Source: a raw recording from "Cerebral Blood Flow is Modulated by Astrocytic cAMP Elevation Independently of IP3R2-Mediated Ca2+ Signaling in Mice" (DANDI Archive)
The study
The authors ask whether a rise in cAMP in astrocytes, the cells that wrap the brain's blood vessels, changes vessel diameter, and whether that needs calcium release through IP3 receptor type 2 (IP3R2). bPAC, a bacterial enzyme that makes cAMP under blue light, was expressed in mouse cortical astrocytes by AAV.

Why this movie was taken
It is one of many recordings, collected to compare IP3R2-knockout with wild-type mice; it may be uneventful. An awake male knockout, about 15 weeks old, with bPAC is filmed from above over somatosensory cortex with a one-photon macroscope. Left: Pink Flamindo fluorescence in astrocytes (brighter when cAMP rises); vessels are dark and single cells are not resolved. Right: smoothed change from the first 18 s, mid-grey for none, black -12%, white +12%. Blood volume, movement and bleaching also alter brightness; neither motion nor bleaching was corrected. Blue light is on from 18.9 to 19.9 s; the even flash then is light leaking into the camera. The clip is 150 frames, 0 to 119.2 s, 0.8 s apart, each averaging 4 raw frames, cut from a longer recording. Spatial scale not recorded.

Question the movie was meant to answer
In a mouse lacking IP3R2, do the astrocyte cAMP signal and the vessels change after a blue-light pulse, and if so when and where?

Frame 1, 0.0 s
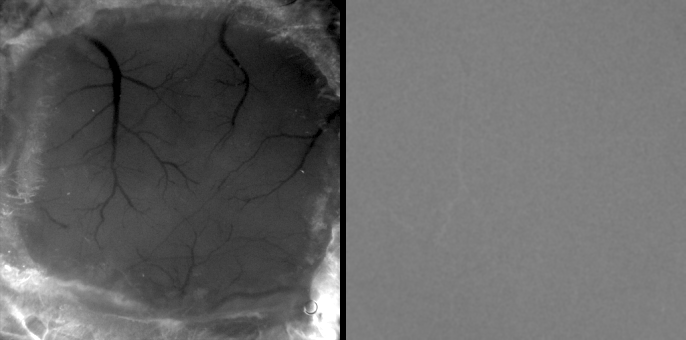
The astrocytes of this awake knockout mouse form a continuous sheet through the cortex and wrap its vessels with their endfeet. They carry Pink Flamindo, whose brightness reports cAMP, and bPAC, which will make cAMP from ATP under blue light. The vessels appear dark because haemoglobin absorbs the light, so a vessel that fills or widens should darken its course and one that empties or narrows should lighten it. The wide, branching trunks are probably surface veins, with some finer branches perhaps arterioles, but nothing here labels vessel type.

In normal brain, vessel tone is set by contractile mural cells, which respond to signals from neurons, endothelium and astrocytes. IP3R2 is the main route for calcium release from astrocyte stores, and it is missing here. The pulse therefore asks whether cAMP can rise, and vessels respond, without that route.

The cortex is now at rest, 19 s before the light. The change map is almost uniformly mid-grey, so astrocyte cAMP and blood volume sit near their baseline average. Only the largest trunk and its lower branches show as faintly lighter lines, which could mean slightly less blood in them than the baseline average, or a slight movement of the awake animal's brain.

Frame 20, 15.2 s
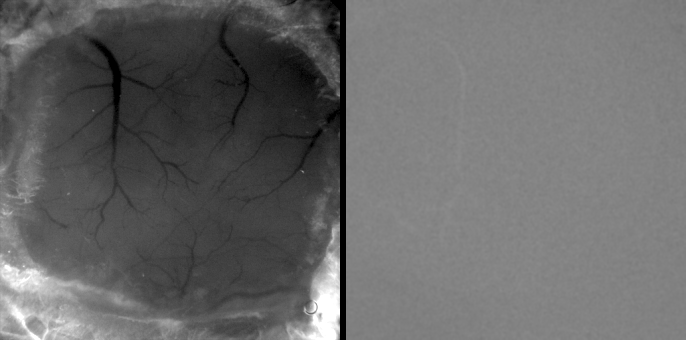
The unstimulated cortex fluctuates on its own, so vessel brightness is already moving before bPAC has been activated. Around 4.8 s the largest trunk lightens about 1% beyond its surroundings, the vessels nearer the window's edge lighten less, and the tissue between them rises by 0.5-1%. By 8.0 s roughly half of this remains, and by 9.6 s it is gone. The trunk then turns darker than its baseline average from 10.4 s, most clearly with its whole tree at 13.6 s, and is marginally lighter again at 15.2 s.

A change that picks out the vessels and reverses within seconds fits a brief fall and return of blood volume better than a cAMP rise, which should brighten the astrocyte sheet between vessels and last longer. In awake mice, spontaneous vasomotion and arousal do this. Blood in the window is not the whole story, however: the bone along the upper rim brightens as much as the trunk's surroundings, up to about 2%, and at 4.8 s much of the field, bone included, shifts very slightly. Movement of the animal or a change in the light reaching the whole head therefore probably contributes. Any response to the pulse must be larger or longer-lasting than this swing.

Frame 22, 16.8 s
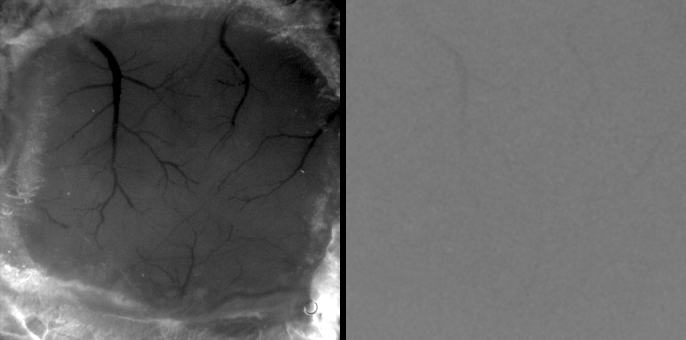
The cortex's vessels probably gain a little blood again, so spontaneous fluctuation continues as the pulse approaches. The largest trunk passes from marginally lighter than baseline at 15.2 s, through neutral at 16.0 s, to slightly darker at 16.8 s. Its upper side branch and parts of the other large vessels also darken faintly, while the tissue between them dims to about 0.7% below baseline.

More haemoglobin in the surface vessels would explain their darker lines, and an astrocyte cAMP fall would not favour the vessels. The tissue dimming is a weaker sign of blood in unresolved capillaries, because the bone around the window dims almost as much; a change in the light reaching the whole field, slight movement or bleaching could contribute. The change is no larger than the lightening near 4.8 s, and bPAC is still unlit, so it says nothing about IP3R2. It does mean that slight vessel darkening just after the pulse could simply continue this fluctuation.

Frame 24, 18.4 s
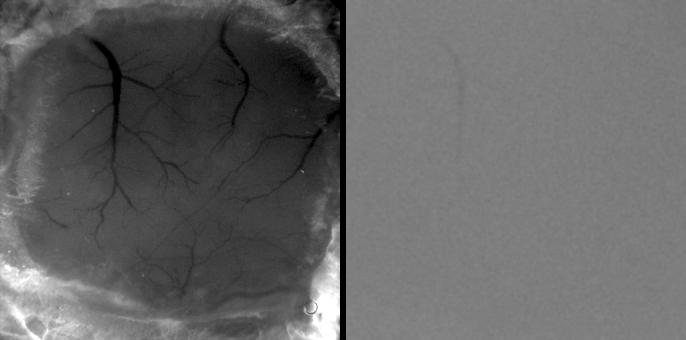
The cortex reaches the light pulse close to its resting state, with only its largest trunk still fluctuating. The faint dimming of the tissue seen at 16.8 s is gone by 17.6 s, when the trunk is almost neutral and some of its lower branches are marginally lighter. By 18.4 s the trunk is slightly dark again, along a narrower line, while the other large vessels and the astrocyte sheet stay at baseline. The upward creep in blood volume suggested in the last note therefore did not continue, and the quick recovery of the tissue argues against bleaching as its cause.

Such small reversals between neighbouring frames probably reflect residual vasomotion, pulse or breathing, or slight brain movement; a narrow line along a high-contrast vessel is what a tiny shift would produce. Pink Flamindo gives no sign of a cAMP change, as expected with bPAC still unlit. This is a nearly flat reference for judging the response.

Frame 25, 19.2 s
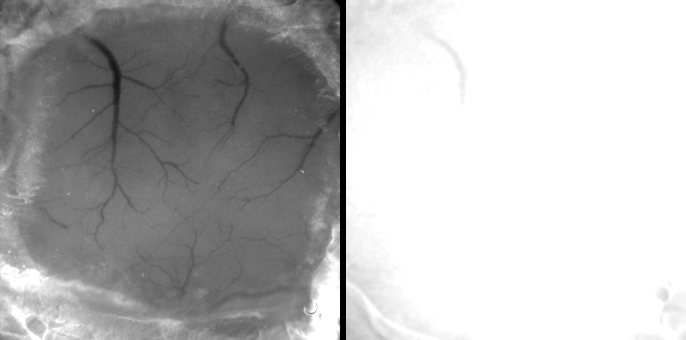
The astrocytes are now under blue light, so bPAC should be switching on: light absorbed by its flavin-binding domain activates the attached cyclase, which makes cAMP from ATP. From work on bPAC elsewhere, this starts quickly and continues for seconds after the light ends, because the enzyme relaxes slowly in the dark. This step needs no calcium, so losing IP3R2 should not block it directly.

None of this can be read yet. Almost the whole field passes +12% within one frame, including the bone around the window, which is leaked light and not Pink Flamindo reporting cAMP. The largest trunk brightens less than the cortex beside it, probably because its haemoglobin absorbs much of the blue light; that is not evidence of dilation. The vessels keep the same courses, with no clear change in width, though the flash lowers their contrast. Any real response must be judged once the light is off.

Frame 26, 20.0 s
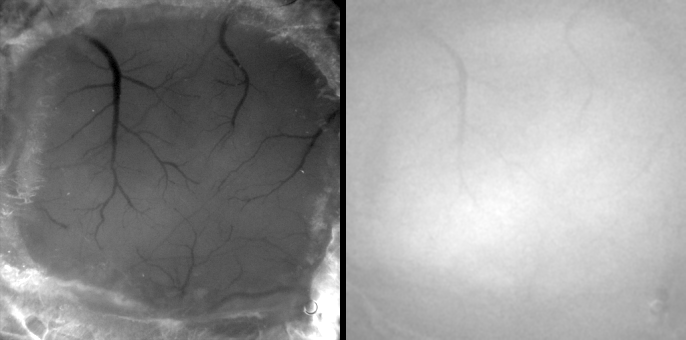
The astrocytes have just come out of the light, and bPAC should still be making cAMP because the activated enzyme relaxes slowly in the dark. Whether Pink Flamindo is already reporting that rise cannot be settled yet. The cortex remains above baseline, nearing +12% in a broad patch of its lower central part. The bone around the window is also raised by several percent, however, and bone holds no astrocytes. This averaged frame therefore probably still contains the tail of the pulse. The patch could be an early cAMP rise where bPAC and sensor are strongest, or simply where the blue beam was brightest.

The largest trunk, its branches and a neighbouring vessel are raised less than the tissue around them but are still above baseline, as expected if haemoglobin absorbs the leaked light. Their courses and widths look unchanged, so there is no sign of dilation or constriction. If the patch outlasts the brightness over bone, astrocyte cAMP becomes the better explanation.

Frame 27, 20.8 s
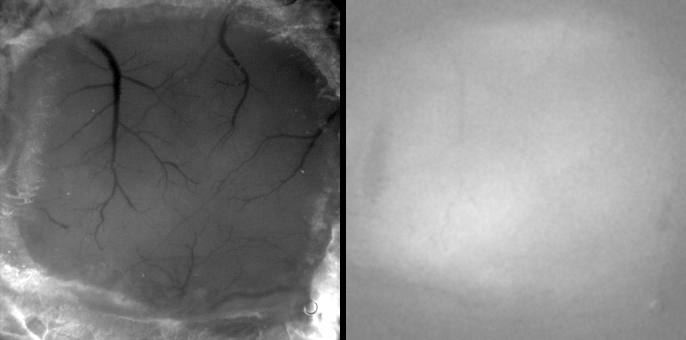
The astrocytes now probably hold raised cAMP, made by bPAC that is still active in the dark about a second after the pulse. The bone around the window has fallen to 1-2% above baseline, while the cortex stays about 6% up and the lower central patch about 9%. The rise now follows the window's outline, as Pink Flamindo in astrocytes should, so the patch has passed the test set at 20.0 s. It probably marks stronger bPAC or sensor expression, or more blue light. Some of the remaining brightness over bone may be cortical fluorescence scattered sideways.

Brief photoactivation of the sensor by blue light remains possible, because Pink Flamindo is built from the red protein mApple (PMC5544736), and the mApple-based calcium sensor R-GECO1 is photoactivated by blue light (PMC3586699). In cultured cells, however, blue light alone raised Pink Flamindo little without bPAC (PMC5544736). Persistence or further growth would favour cAMP.

The vessels have nearly vanished from the change map, leaving a faint, less raised line along the largest trunk. They have therefore brightened almost in proportion to the tissue, with no clear dilation or constriction yet. An early cAMP rise without IP3R2 would fit bPAC's independence of calcium.

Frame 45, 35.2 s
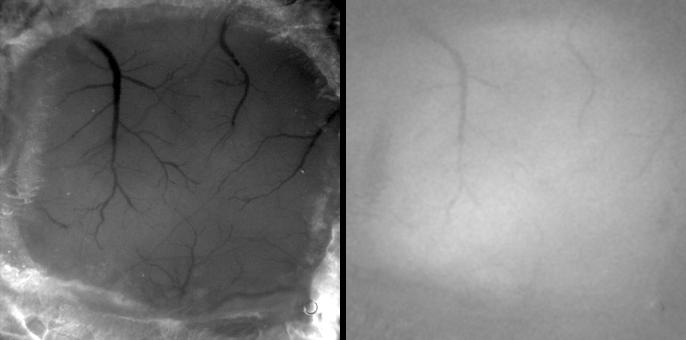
The astrocytes probably keep cAMP raised about 15 s after the pulse. The cortex holds a plateau of roughly 6% above baseline, and the lower central patch one of 8-9%, highest around 26-30 s; by 35.2 s they stand near 5% and 7-8%, in a dip shared with the bone and the vessels. This persistence weakens brief photoactivation of the sensor as the explanation, though a longer-lived light effect on Pink Flamindo is not excluded, because the signal barely grows after the light. If it is cAMP, synthesis by slowly relaxing bPAC may now be balanced by phosphodiesterase breakdown, or the sensor may be near its limit. Either way, the rise happens without IP3R2. The bone stays about 1% up in parallel, so that remainder is more likely scattered cortical light than leak from the pulse.

The vessels fluctuate around a shifted level. The largest trunk is less raised than the tissue beside it by 0.8% on average, most at 23.2, 28.0 and 35.2 s and least at 25.6 and 30.4 s, and other large vessels are less raised by about half as much. The swings resemble those before the pulse and fit vasomotion or slight movement. The average offset could mean slightly more blood, but vessels should also brighten less simply because less of their light comes from the sensor. The lower trunk keeps its width to within about 1%, so no dilation is resolved.

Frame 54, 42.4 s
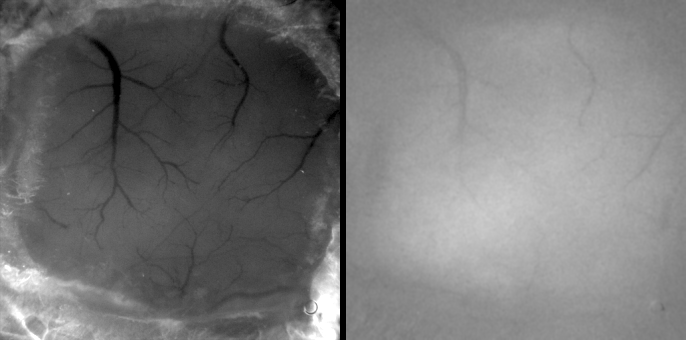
The astrocytes probably still hold raised cAMP about 22 s after the pulse, and that level is starting to ease. Most of the cortex is now about 4% above baseline and the lower central patch about 6%, slightly below 35.2 s; the height of the cortex above the bone has also fallen, from roughly 4.5 to under 4%, so the easing is not only a shared drift. Slowly relaxing bPAC with continuing phosphodiesterase breakdown would produce such a decline, but the raw fall is not steady: the patch brightens to about 8% at 40.0 s before dimming by 41.6 s. The bone rises and falls with it, and the largest trunk lightens at the same moment, so most of this swing is probably blood volume, movement or light shared across the field, not cAMP.

The vessels still sit below the tissue's rise for most of the interval. The trunk is about 1% less raised until 37.6 s, only slightly so at 38.4 and 39.2 s, marginally brighter than its surroundings at 40.0 s, and about 1% less raised again at 41.6 and 42.4 s, when the other large vessels also show. The reversal at 40.0 s fits continuing vasomotion or slight brain movement. The recurring lower level could be a little extra blood or simply weaker sensor light from over the vessels; no vessel clearly changes width.

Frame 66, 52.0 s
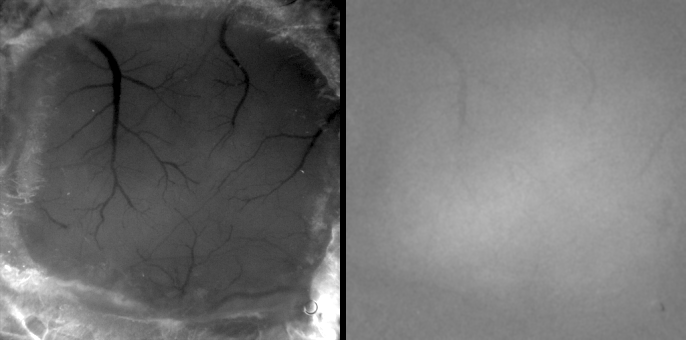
The cortex loses much of its raised signal in this interval, and falling astrocyte cAMP is probably the main reason. The lower central patch eases from about 6.5 to 4.4% above baseline, and the tissue around the largest trunk from about 2.6% to just under 1%. Most of this happens after 47.2 s, following several seconds of little change. The surrounding bone also dims, by about 1% after 47.2 s, so a shared drift or swing steepens the raw fall; measured against the bone, the cortex still drops from nearly 4 to about 3%. Relaxing bPAC, with phosphodiesterase outpacing synthesis, would do this. The trunk's territory is losing proportionally most, leaving a raised band from the patch across the middle of the cortex. Faster cAMP clearance there or extra blood in its unresolved vessels could explain the difference.

The vessels keep reversing: the trunk fades at 45.6 s, becomes marginally lighter than its surroundings at 47.2 s, and is darker again by nearly 1% from 48.8 s, with other large vessels joining. The lower trunk's width is unchanged within about 1%, so without IP3R2 there is still no resolved dilation or constriction, and a small gain of blood cannot be excluded.

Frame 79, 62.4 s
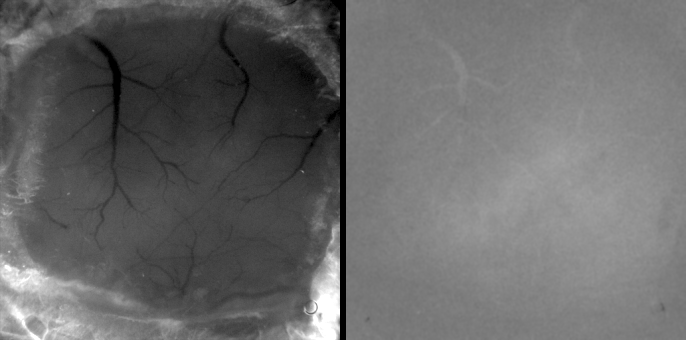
The astrocytes are probably returning toward resting cAMP about 43 s after the pulse, as bPAC relaxes and phosphodiesterase outpaces synthesis. The lower central patch stays near 4% above baseline until about 55 s, jumps briefly to 5% at 56.0 s, then falls to just under 2% by 62.4 s, leaving a weak diagonal band. The jump is shared by the bone and accompanied by a lighter trunk, and it is gone in one frame, so it is not a cAMP rise. Apart from it, the signal does not recover after the drop near 50 s, so a brief blood-volume swing cannot explain that whole loss.

The raised region is also changing place. The tissue around the largest trunk is at or just below baseline, while mid-cortex and the cortex below the edge vessel, which never rose as high as the patch, now match or exceed it. Astrocytes there probably clear cAMP more slowly, although regional blood could contribute; a fixed pattern of expression or light alone would simply fade in proportion.

The vessels keep reversing: the trunk turns slightly lighter at 55.2 and 56.0 s, nearly neutral at 57.6 s, darker down to its lower fork at 59.2 s, and lighter along its upper part and side branches at 62.4 s. Paired light and dark edges at 60.8 s suggest some brain movement. This latest lightening could mean less blood in these vessels, but it resembles the pre-pulse swing, and no width change is clear.

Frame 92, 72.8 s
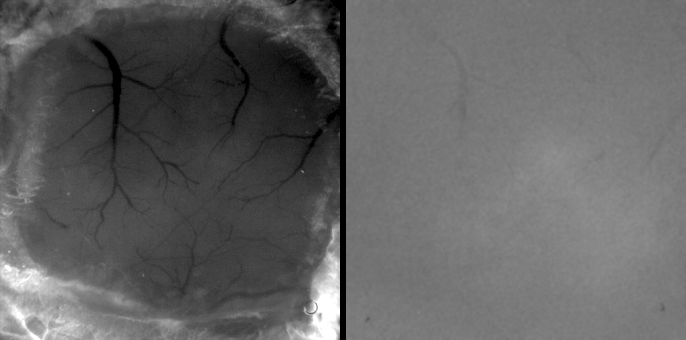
The astrocytes' raised signal is now almost gone, consistent with cAMP near its resting level about 53 s after the pulse as phosphodiesterase finishes clearing it. The diagonal band is slightly stronger at 64.0 s, drops by 67.2 s, partly recovers at 68.0-69.6 s and drops again at 70.4 s. The bone rises and falls with it, so these steps are mostly a shared swing laid over a steadier decline. By 72.8 s the original patch is back at baseline, and what remains, under 1% above it, lies in mid-cortex and in the cortex below the edge vessel; the tissue around the largest trunk sits perhaps 1% below baseline. Bone outside the window has dimmed by about as much, so "near baseline" cannot be read as exactly resting cAMP.

The lightening of the vessels at 62.4 s persists at 63.2 and 64.0 s, when the neighbouring large vessel joins it, but by 64.8 s the trunk is slightly darker than its surroundings. Its lower part and fork lighten again at 68.0 s, then the whole tree and the edge vessel darken at 70.4 s and remain faintly dark at 72.8 s. Emptying and refilling with blood, or slight brain movement, could do this. Vessel widths look unchanged, so no sustained response is evident without IP3R2.

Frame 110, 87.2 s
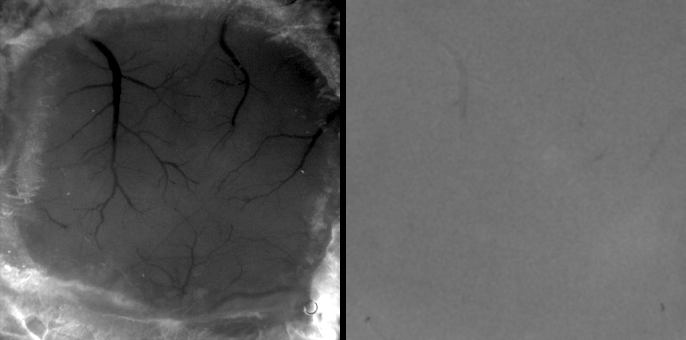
The astrocytes are probably close to resting cAMP about 67 s after the pulse, with a slower shared fall now carrying much of the cortex below its starting brightness. What is left of the raised signal shrinks to a barely lighter spot in mid-cortex and a broader faint area below the edge vessel, which is the last to fade and stays about 0.5% above the bone. The difference between such areas and the rest of the field is less sensitive to uniform bleaching than absolute brightness, so its near disappearance supports cAMP clearance, probably by phosphodiesterase. Most of the tissue is now roughly 1.3% below baseline, and the bone is down almost as much, so bleaching or another common change is likelier than cAMP falling below rest. Part of it is reversible: tissue and bone brighten together at 83.2 s, by about 1% in the cortex, before dimming again.

The vessels keep reversing. The trunk is slightly lighter than its surroundings at 75.2 s, darker by 77.6 s, partly lighter at 82.4 and 83.2 s, and darker again at 84.8 and 87.2 s. Without a clear width change, this still fits vasomotion or slight movement, not a sustained response. One short stretch of a finer branch from the edge vessel differs: it stays slightly dark throughout, by roughly 0.6%, even when the trunk lightens.

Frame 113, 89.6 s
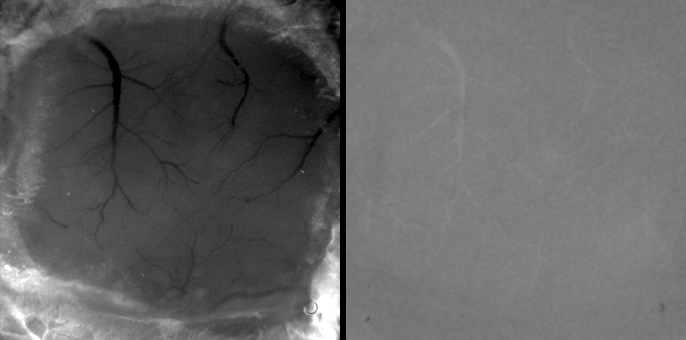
The cortex is probably losing a little blood volume, in a fast reversal resembling the spontaneous swing near 4.8 s. The largest trunk goes from slightly dark at 87.2 s to a narrower dark line at 88.0 s. By 88.8 s its lower fork is lighter, and by 89.6 s so are the trunk, its side branches and, faintly, the neighbouring large vessel. Less haemoglobin along these vessels would do this, but a light edge beside a dark one on the trunk at 88.8 s suggests that slight brain movement contributes. No vessel clearly changes width.

The tissue between vessels brightens by a little over 1%, back near baseline. The bone rises with it by about half as much, so only part of the brightening needs extra light from cortex that holds less blood; the rest is shared across the field, as in earlier swings. A new astrocyte cAMP rise is unlikely, because the vessels change with the tissue and the former lower central patch does not reappear. Starting about 69 s after the pulse, this is poor evidence for a delayed response to bPAC.

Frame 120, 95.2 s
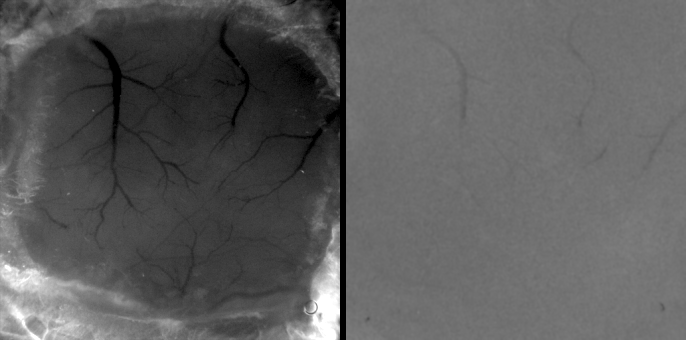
The cortex regains blood volume through a short series of reversals, again most like spontaneous vasomotion or arousal. The lightening at 89.6 s has largely gone by 90.4 s, and the largest trunk is dark at 91.2 s, only slightly so at 92.8 s, and lighter along its upper part at 93.6 s. It then darkens within 1.6 s. By 95.2 s the neighbouring large vessel and the one at the window's edge are dark too, and the tissue between them is about 1.5% dimmer than at 93.6 s. More haemoglobin in several vessel territories would explain the vessels, although slight movement could sharpen the lines; the bone dims by about 1%, so much of the tissue change is shared.

The short stretch of the edge vessel's branch stays dark at about 0.6-0.9% below its surroundings, even while the trunk lightens, and slightly darker than in the last interval. A slow local gain of blood or a small displacement would explain this better than a passing fluctuation; no widening is resolved. The mid-cortex trace of raised signal is barely detectable, so astrocyte cAMP probably remains near rest, and nothing here suggests a delayed bPAC response.

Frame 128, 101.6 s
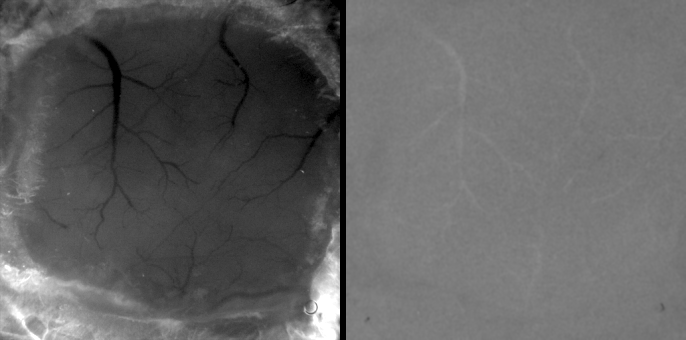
The cortex again gains and then loses blood volume within seconds, ending with the surface vessels lightened together, as near 4.8 s and 89.6 s. The darkening at 95.2 s breaks up by 96.0 s, when the largest trunk's lower fork is lighter while its upper part is still faintly dark. The lower trunk is lighter at 97.6 s, the upper trunk dark again at 99.2 s and neutral at 100.8 s. By 101.6 s the trunk, its branches and parts of the neighbouring and edge vessels are all lighter, and the tissue between them has risen by about 1%, with the bone rising about half as much. Less haemoglobin, from vasomotion or arousal, would explain the vessels; slight movement may add to it, and no narrowing is resolved.

The short stretch of the edge vessel's branch stays dark throughout and is only somewhat weaker at 101.6 s, when the far end of the branch lightens. The shared swing therefore passes over it without erasing it, which points to a lasting local difference in filling or position. The former cAMP patch does not return, so a late astrocyte response remains unlikely.

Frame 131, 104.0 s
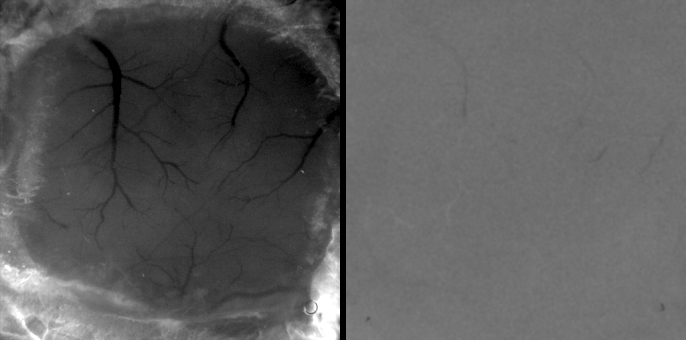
The cortex regains blood volume within about 1.6 s, ending the synchronous lightening of 101.6 s just as the earlier episodes ended. By 102.4 s only faint light traces remain along the largest trunk and the other large vessels. By 103.2 s the trunk's upper part is slightly dark, and the tissue between vessels has dimmed by about 0.8%, to more than 1% below baseline, with the bone dimming by about 0.6%. Refilling of the surface vessels would explain their part, and so fast a reversal, shared with bone, does not fit astrocyte cAMP.

At 104.0 s the vessels no longer change together: the upper trunk and edge vessel are faintly dark, while one arm of the trunk's lower fork and a small separate vessel are faintly light. This mix suggests slight brain movement as well as uneven filling. The short stretch of the edge vessel's branch is at its usual dark level, about 0.8% below its surroundings. No width change or returning cAMP patch is evident.

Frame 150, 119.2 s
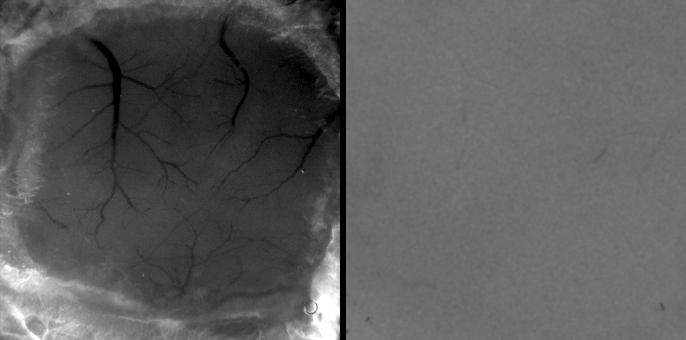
The cortex ends the clip with astrocyte cAMP probably near rest and surface vessels still fluctuating. The largest trunk's fork and branches are lighter at 104.8 s, the trunk is dark at 106.4-107.2 s, and its fork is lighter at 108.8 s. The upper part and side branches lighten at 111.2-112.0 s, but the trunk is dark again by 113.6 s. At 117.6-118.4 s the whole tree lightens by about 0.6% against its surroundings, one of the clearest episodes since the pulse, and it is nearly neutral by 119.2 s. These reversals still fit vasomotion with slight movement, as before the pulse.

The short stretch of the edge vessel's branch deepens to nearly 1% below its surroundings and stays there. Extra blood there or a small lasting displacement could explain this, and with no widening resolved it is weak evidence of dilation.

The former cAMP patch has not returned, and cortex and bone have sunk together to about 1.5% below baseline. Overall, astrocyte cAMP probably rose after the pulse and cleared over about a minute without IP3R2. No vessel dilation or constriction was resolved. In cultured cells blue light alone barely raised Pink Flamindo (PMC5544736), but a recording without bPAC would be needed to exclude a direct light effect here.

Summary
Astrocytes wrap the cortical vessels, whose mural cells set tone. Here bPAC should make cAMP inside the astrocytes under blue light, and Pink Flamindo should report it, without IP3R2. Before the pulse, vessels, tissue and even the upper bone rim briefly lightened near 4.8 s, so blood volume, brain position or light across the field already fluctuated. The whole-field flash, most intense at 19.2 s, is leaked light. By 20.8 s the cortex stayed about 6% above baseline, and a lower central patch about 9%, while the bone had fallen to 1-2%. The rise held a plateau to about 35 s, highest near 26-30 s, then declined. The last raised signal lay not in the patch but in mid-cortex and below the edge vessel, and had almost gone by 73-87 s. This fits bPAC relaxing in the dark while phosphodiesterase breaks cAMP down. Many frame-to-frame steps in the tissue were shared with bone and are not cAMP. Large vessels kept lightening and darkening within seconds. By 119.2 s cortex and bone were both about 1.5% below baseline, probably from bleaching or another shared drift.

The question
Partly answered. Astrocyte cAMP probably rose within about a second of the pulse ending (20.8 s), across the window and most in the lower central cortex, stayed high to about 35 s, halved between about 48 and 69 s depending on region, and was near rest by 73-87 s. The flash hides its onset, and without a bPAC-free control a direct light effect on the sensor remains possible, although blue light alone barely raised Pink Flamindo in cultured cells (PMC5544736). No vessel dilation or constriction was resolved: the lower part of the largest trunk kept its width within about 1%. Large vessels did brighten about 1% less than the tissue beside them at 21-36 s, and this faded with the tissue signal. Similar offsets appear in two other knockout recordings, one from this mouse, and in two wild types. They may only reflect less sensor light from over vessels, but a small gain of blood cannot be excluded. Wild types also show the cortical rise; single recordings cannot show what IP3R2 contributes.

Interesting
1. The raised signal faded at different speeds. Measured against bone, it halved at about 48 s around the largest trunk, 58 s in the lower central patch, 61 s in mid-cortex and 69 s below the edge vessel, and another recording from this mouse gives the same order. Different expression or light alone would scale the signal, not shift its timing, unless the sensor saturates; the slowest area was not the brightest, which argues against that. Regional differences in cAMP clearance are plausible, and regional blood could contribute. A phosphodiesterase inhibitor, haemoglobin imaging and expression maps would help separate these.

2. The large vessels lightened together repeatedly, as near 4.8 s before the pulse and at 63.2, 89.6, 101.6 and 111.2 s after it. Shared vasomotion or arousal could briefly lower blood volume in several territories. I am confident of the recurrence, but not of a rhythm or of blood as the sole cause, because bone brightness moves with the tissue. Pupil and running records, motion correction and reflectance imaging of haemoglobin would test it.

3. A short stretch of the edge vessel's branch darkened gradually after the pulse, from about 0.2-0.3% below its surroundings near 35 s to nearly 1% by the end, through every reversal of the trunk. It did not do so in the other recording from this mouse. Slow local filling is possible, but so is displacement; confidence in dilation is low. Two-photon diameter measurement and repeated trials would decide.

